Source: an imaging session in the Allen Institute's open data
# Deep visual cortex in a sprinting mouse: cells for the picture, cells for the gap

Most of the excitatory cells in this patch of deep primary visual cortex have little to say about eight pictures that the mouse has studied for weeks. A quarter answer a picture's arrival, usually one picture each. A much smaller set works in the grey gaps between pictures. Some of these climb to high activity when a picture fails to appear, provided the mouse is running. One ramps up before each picture, and ramps three times higher once the mouse has waited long enough for a reward to be possible and has begun to slow in anticipation.

The mouse adds a twist. It halts its sprint promptly when the picture changes, but often licks a moment too late. Its score says that it missed nearly half of the picture changes, yet its cortex and its legs registered almost all of them. That accident separates seeing a change from being paid for it, and shows that much of what looks like adaptation in the picture-selective cells follows the pause to drink.

## The circuit and the experiment

Primary visual cortex receives signals from the eye through the thalamus. Its deep excitatory cells combine this input with local inhibition, feedback and signals about arousal, and send the result to other cortical areas and to structures that guide movement. The cells here lay 375 micrometres below the surface, the depth the Allen Institute uses for layer 5 (Millman and colleagues, 2020). They made the calcium indicator GCaMP6f, which brightens when a cell fires, and were imaged 31 times a second.

There were 206 cells after three probable duplicates were set aside. Some look like dendrites crossing the plane, so "cell" sometimes means part of one. Responses are given as percentage increases in brightness. The surrounding mesh of axons and dendrites, the neuropil, was subtracted from each cell and serves separately as a measure of pooled local activity.

The mouse, a 138-day-old male, watched a natural picture flash for 250 ms, with 500 ms of grey between showings. After an unpredictable number of repeats the picture changed, and a lick within about 750 ms earned water. Licking early postponed the change. The mouse had seen these pictures in 35 earlier sessions, but this was the first in which some showings, 173 in the hour, were omitted. Five minutes of grey came before and after the task, and a short film ended the session.

## Three groups of cells divide up the picture cycle

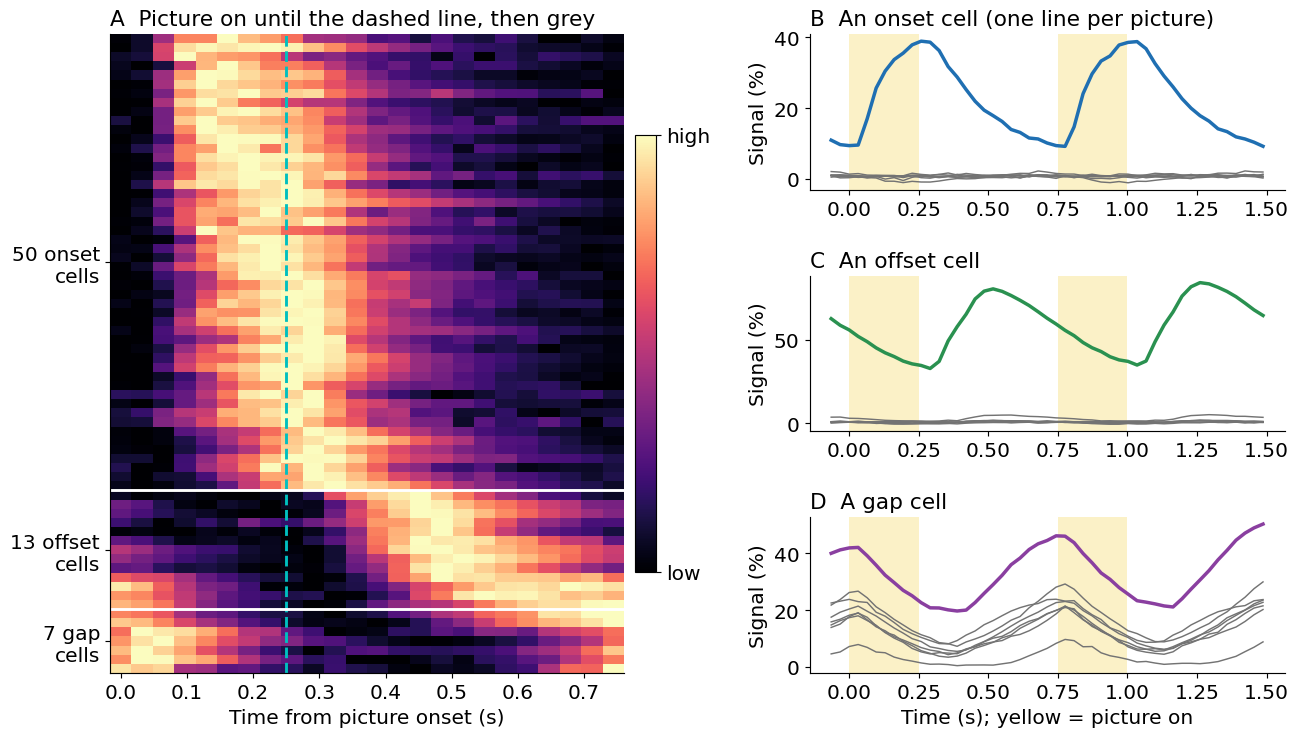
Seventy cells (34%) followed the cycle with a reliable rise of at least 2%. Panel A shows each with its best picture, ordered on one half of the trials and drawn from the other.

Fifty were onset cells, and 37 of these answered only one of the eight pictures. They reached half their peak between 61 and 197 ms after the picture appeared, with a median of 101 ms. Each kept its place in that order: timings from separate halves of the trials correlated at 0.95. The code was sparse but sufficient. The population identified the picture on 94% of held-out showings, where guessing gives 12.5%.

Thirteen offset cells fired when a picture vanished, reaching half their peak a median of 118 ms later. Eight did so for just one picture. No cell answered both the arrival and the departure of the same picture, although four answered the arrival of one and the departure of another. This is what a receptive field with light and dark regions would be expected to do, since removing a picture reverses the local change in brightness.

Seven gap cells rose late in the grey interval and fell when the next picture came. They belong to a wider group of 25 cells (12%) whose firing, inferred from calcium, dropped during pictures to a median of 31% of its level just before. In the offset cells among them, that drop may simply be a response ending. In the two sharpest gap cells, rising activity collapsed by more than 95% within about 100 ms of picture onset. The likely cause is fast inhibition recruited by the picture, though calcium cannot distinguish that from a withdrawal of excitation.

## Seven cells fill an omission, but only on the run

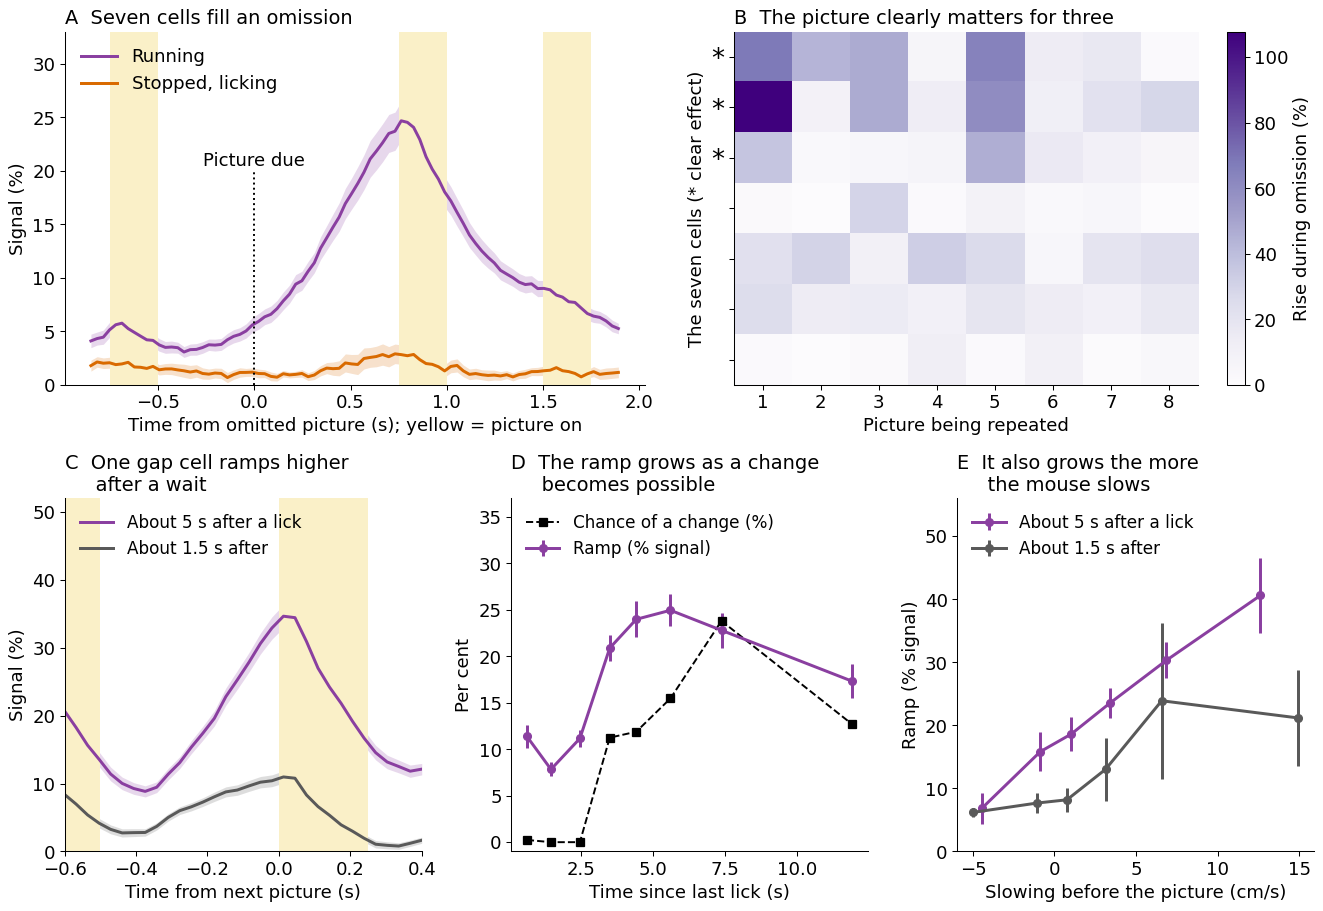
When a picture was omitted, the onset cells did not stand in for it. Forty-eight of the 50 stayed quiet even when the missing picture was their own. A clear rise came from only seven cells (3%): four gap cells, the other two onset cells, and one otherwise unresponsive cell.

Their activity had already begun to climb about 0.3 s before the picture was due. It passed that moment without a step and continued until the next real picture cut it off (panel A). Two of them responded to the first omission the mouse ever saw, and the group's response showed no trend over the hour.

These cells are at home on a blank screen. All seven ranked among the 19 most active during the long grey periods, when they supplied 34% of all inferred firing. Their calcium transients were also slower, halving in 0.20 s against 0.13 s for the other onset cells. The three strongest were large cell bodies grouped in one corner of the field. They fired largely independently (correlations of 0.04 to 0.18), so they were not one cell counted three times.

The response depended heavily on what the mouse was doing. The seven rose by an average of 17% during 73 omissions when it was running, and by under 2% when it stood licking. Licking tends to come soon after a change, but the response was just as absent when the mouse licked later in a series of repeats. On the final grey screen, standing still without licking also nearly silenced them. Eye movements and movement of the brain did not account for the rise.

Unexpectedly, in three of the seven the rise clearly depended on which picture had been repeating (panel B), although the screen was the same grey each time. This is probably not an image of the expected picture. In two of the three, the picture whose omission worked best differed from the one that excited the cell when it appeared.

Other work gives a frame for this. Nitzan and Buzsáki (2025) found that firing in visual cortex ramps through omissions without marking the expected moment. Garrett and colleagues (2020) found such ramps in VIP inhibitory cells in the upper layers, while ramping between pictures was rare in excitatory cells there. The present session shows a few deep excitatory cells behaving similarly. My guess is that they receive a steady drive during running, are held down by each picture to a differing degree, and rebound when the grey lasts. A mere return to rest is not enough: their peak firing during omissions was about 2.4 times their rate during running on the final grey screen.

## One gap cell follows waiting and slowing down

The most unusual cell ramped in the gap after all eight pictures, and the size of its ramp depended on how long ago the mouse had last licked. About 1.5 s after a lick it rose by 7% in each gap. About 5 s after, it rose by 24% (panel C). The task has a similar time course. The chance that the next picture would be a change was essentially zero in the first 2 s after a lick and 11 to 24% beyond 3 s (panel D).

The growth was about threefold in both halves of the session and at matched running speeds. It was also threefold when the same picture had already been shown at least eight times, which argues against adaptation to the picture. Pupil size was nearly identical at the two waits. A second gap cell showed the same growth, 2.9-fold, but its signal faded over the hour and varied with brain movement, making it a weaker case.

It is tempting to call this expectation, but the mouse's legs followed the same schedule. As the wait lengthened, it began to slow ahead of each picture. At the long wait, the ramp was 15% in the third of gaps with least slowing and 33% in the third with most (panel E). Matching the slowing reduced the cell's growth to roughly twofold, and allowing for all measured variables together left just over a third of the dependence on waiting. Outside the task, on a blank screen, the cell fired at about three times its usual rate around 39 spontaneous stops. Its ramp did not, however, predict which repeats would provoke a false stop.

Much of this signal therefore seems tied to slowing down, perhaps through feedback from motor or frontal cortex, and only the remainder might be expectation. The cell's small, bright profile suggests that it may be the ascending dendrite of a deeper neuron.

## The cortex saw the changes that the mouse "missed"

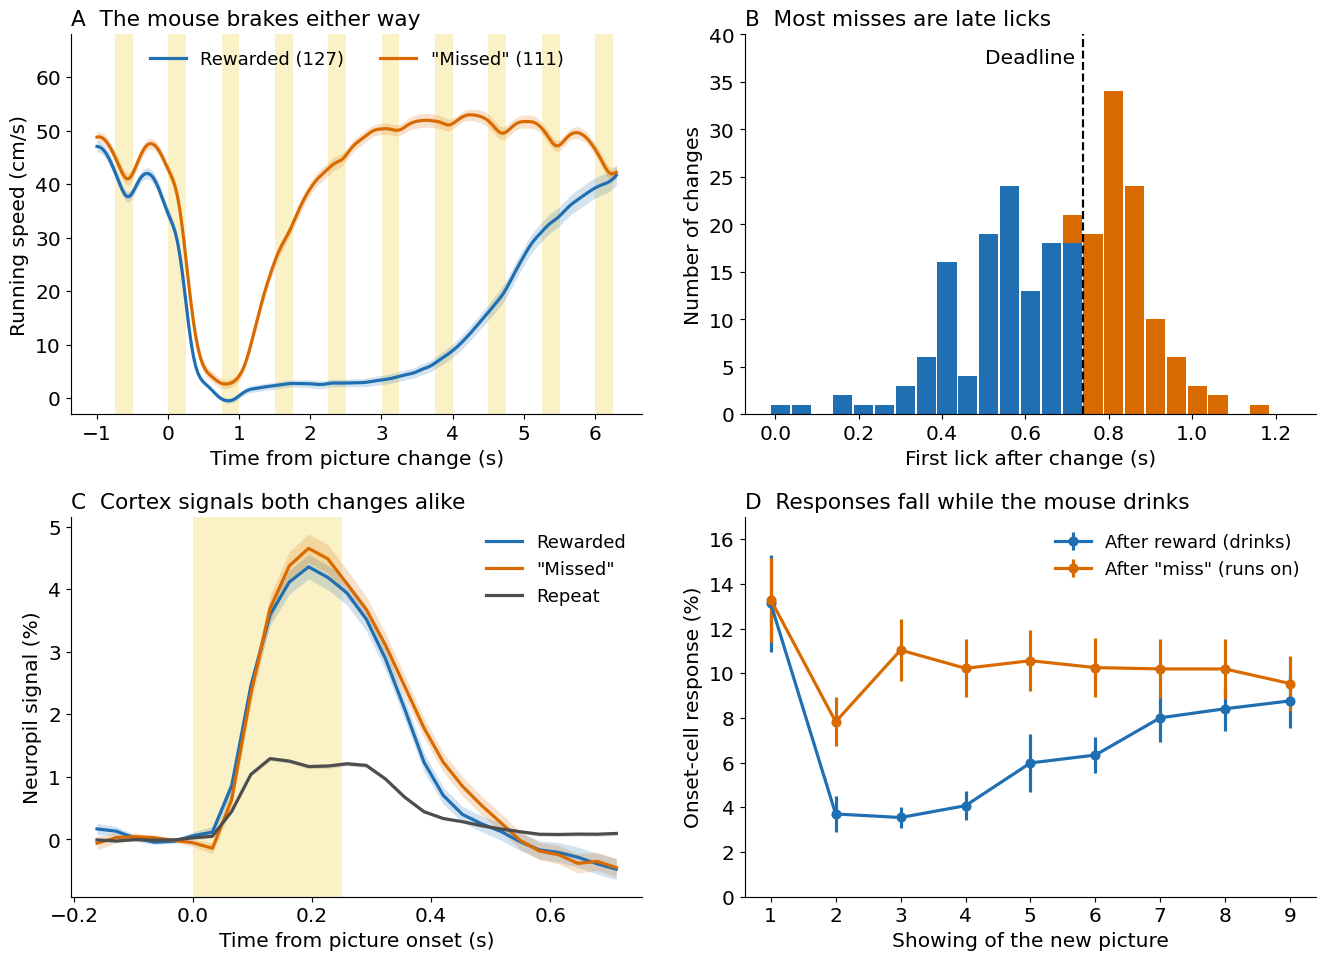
The mouse ran for 80% of the task, typically at 45 cm/s, and earned water on only 127 of 238 changes (53%). But on 97 of the 111 misses it licked within one second, just past the deadline (panel B). Counting these, it answered 94% of changes, against 2 of 36 sham changes in which the picture stayed the same.

It braked hard on hits and misses alike, halving its speed in about 0.26 s (panel A). It was down to 5 cm/s by a median of 0.37 s on hits and 0.42 s on the 97 late trials, in every one of them before the deadline. Yet the first lick came at a median of 0.55 s on hits and 0.83 s on misses. Most of the time was lost between stopping and licking.

Cruising speed hardly mattered. Ranked by speed a second before the change, the slowest and fastest thirds of approaches paid off about equally, at 54% and 49%. Ranked by speed in the last quarter second, they paid off at 71% and 39%, because the mouse did better when it was already easing off.

The cortex treated the two outcomes the same. The neuropil response was 3.3 times that to a repeat on hits and 3.5 times on misses (panel C). Onset cells responded equally, and the population identified the new picture 99% of the time in both cases. Activity in the first 200 ms did not distinguish the outcomes, scoring 0.53 on a scale where 0.5 is chance and 1 is perfect. It scored a marginal 0.59 by 300 ms, when braking was under way. The bottleneck most likely lay downstream, in launching the lick.

## Drinking turns the picture cells down and mimics adaptation

Late licks provide a natural comparison. After a hit, the mouse drank and did not resume running until about 4.8 s after the change. After a late lick it was running again by 1.4 s. The same series of pictures thus reached the cortex in two different states.

On the third to fifth showings, onset cells in the drinking mouse gave a median of 42% of the response they gave in the running mouse. Forty-nine of the 50 were weaker, and their responses recovered as running resumed (panel D). Gaze was the same in both conditions and resting brightness changed by less than 1%, so neither a shifted image nor lost focus is a likely explanation. The pupil was 9% narrower during drinking.

Running is known to strengthen visual responses. One proposed route has VIP cells relieving excitatory cells of inhibition, though that account is disputed (Pakan and colleagues, 2016). Here stopping, licking, reward and falling arousal came together, and any of them could contribute.

Judged only after rewards, onset cells would appear to lose over 70% of their response within two repeats. With the mouse running, the typical onset cell brightened just 1.3 times as much for the first showing as for repeats. Twenty cells adapted reliably, and six actually grew stronger with repetition. But these cells were picked for answering repeats, and among cells picked for answering changes the typical ratio was about 2.2. Fourteen cells with no reliable response across repeats did respond to changes.

Pooled activity adapted strongly even during running. A change raised the neuropil response 3.4-fold. Inferred firing, a measure that favours large bursts, rose 4.4-fold across all cells and 3.5-fold in the onset cells themselves, which supplied nearly half of the increase. The cells that keep reporting which picture is present thus also help to report that it has changed, joined briefly by others. Synapses that weaken with use would produce such a signal, as Hu and colleagues (2021) proposed for this task.

## A larger response is not enough to make the mouse stop

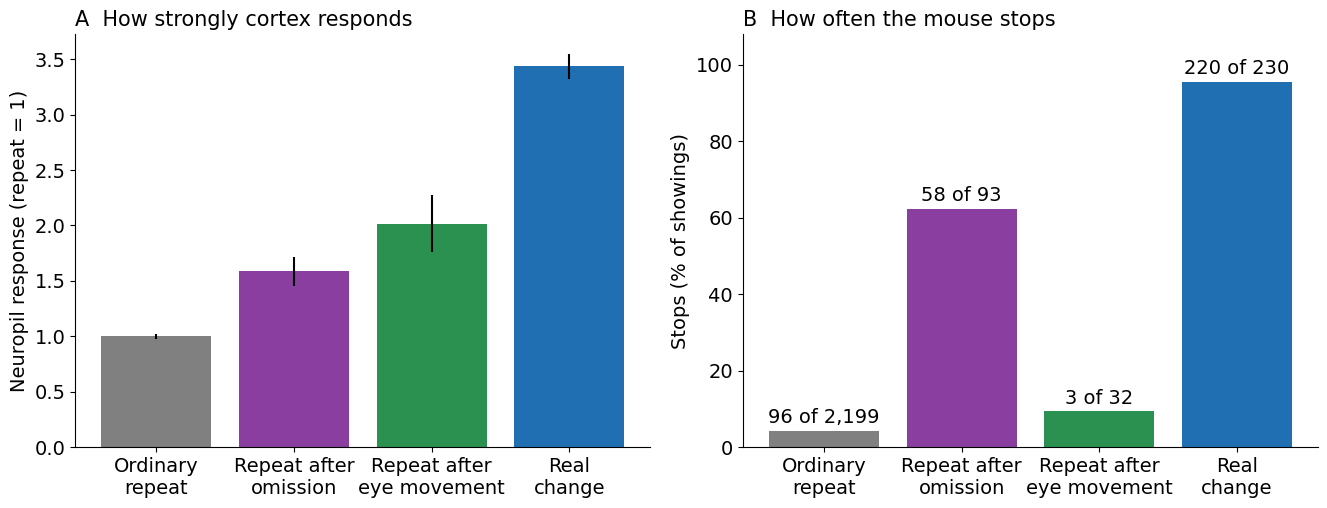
If weakened synapses are the memory of the last picture, anything that lets them recover or bypasses them should imitate a change. Omissions did. The unchanged picture that followed one evoked 1.6 times the usual neuropil response, and the running mouse stopped for it on 58 of 93 occasions (62%). It stopped for 4% of ordinary repeats and for only 2 of 73 omissions themselves. The error was still present in the last third of these trials. Hu and colleagues reported the same pattern of errors in other mice.

Eye movements gave a second test. When the eyes jumped during the grey gap, the next showing of the same picture evoked about twice the usual response. This held over 144 such events, compared with repeats matched for picture and running. Eye movements on a blank screen evoked some activity too, but far too little at that delay to explain the increase. Presumably the shifted picture fell on inputs that had not adapted.

Yet the mouse was fooled less often, stopping on three of the 32 occasions when it was running and had not just licked. Most eye movements came soon after a pause, early in the wait. At waits under 3 s the mouse stopped after none of 22 eye movements and after 23 of 42 omissions. At longer waits it stopped after 3 of 10 eye movements, against about 70% of omissions and 7% of ordinary repeats. Eye movements may therefore mislead it once a change is possible.

Of 76 ordinary repeats that happened to evoke more than the median change response, only five produced a stop. After omissions, the size of the rise did not predict a stop, although the absolute level of activity did so weakly. A fixed threshold on activity in this patch therefore cannot explain the decision. The mouse may pool over much more cortex, or partly discount changes that it causes itself. Visual cortex is known to receive a signal about eye movements from the pulvinar, a part of the thalamus (Miura and Scanziani, 2022), but this session does not show that the signal was used.

## A film wakes half of the quiet majority

In all, 121 cells had no reliable response to pictures, changes or omissions. Many were not simply unhealthy or blind. When a 30-second film played ten times, 63 of them responded at repeatable moments with peaks above 10%. Across the whole population, 131 cells (64%) did so.

The typical quiet cell was 3.4 times as active during the film as during the task. The pupil was wider during the film, but the group's activity was still 2.5 times higher when only periods with a smaller pupil were compared, or only periods of standing still. It was also 2.9 times that in the grey period immediately before, which excludes slow drift.

Familiar pictures are known to evoke less activity than new ones (Garrett and colleagues, 2020), so weeks of training may have thinned the response. But the film also offers motion, far more variety and less chance to adapt, and narrowly tuned cells may merely have found their feature in it. Either way, eight pictures reveal only part of what this population can signal.

## How far this reaches

These measurements come from one plane in one mouse on one day, and nothing was manipulated to test the proposed mechanisms. The responsive fractions are probably low estimates: calcium imaging misses weak firing, and accepting rises of 1% gives about 80 onset cells. The firmest results are the order of responses across the cycle, the equal signalling of rewarded and missed changes, and the weakening of both picture and omission responses when the mouse stops to lick. The waiting cell and the eye-movement result rest on few cells or few events and need confirming in other animals.

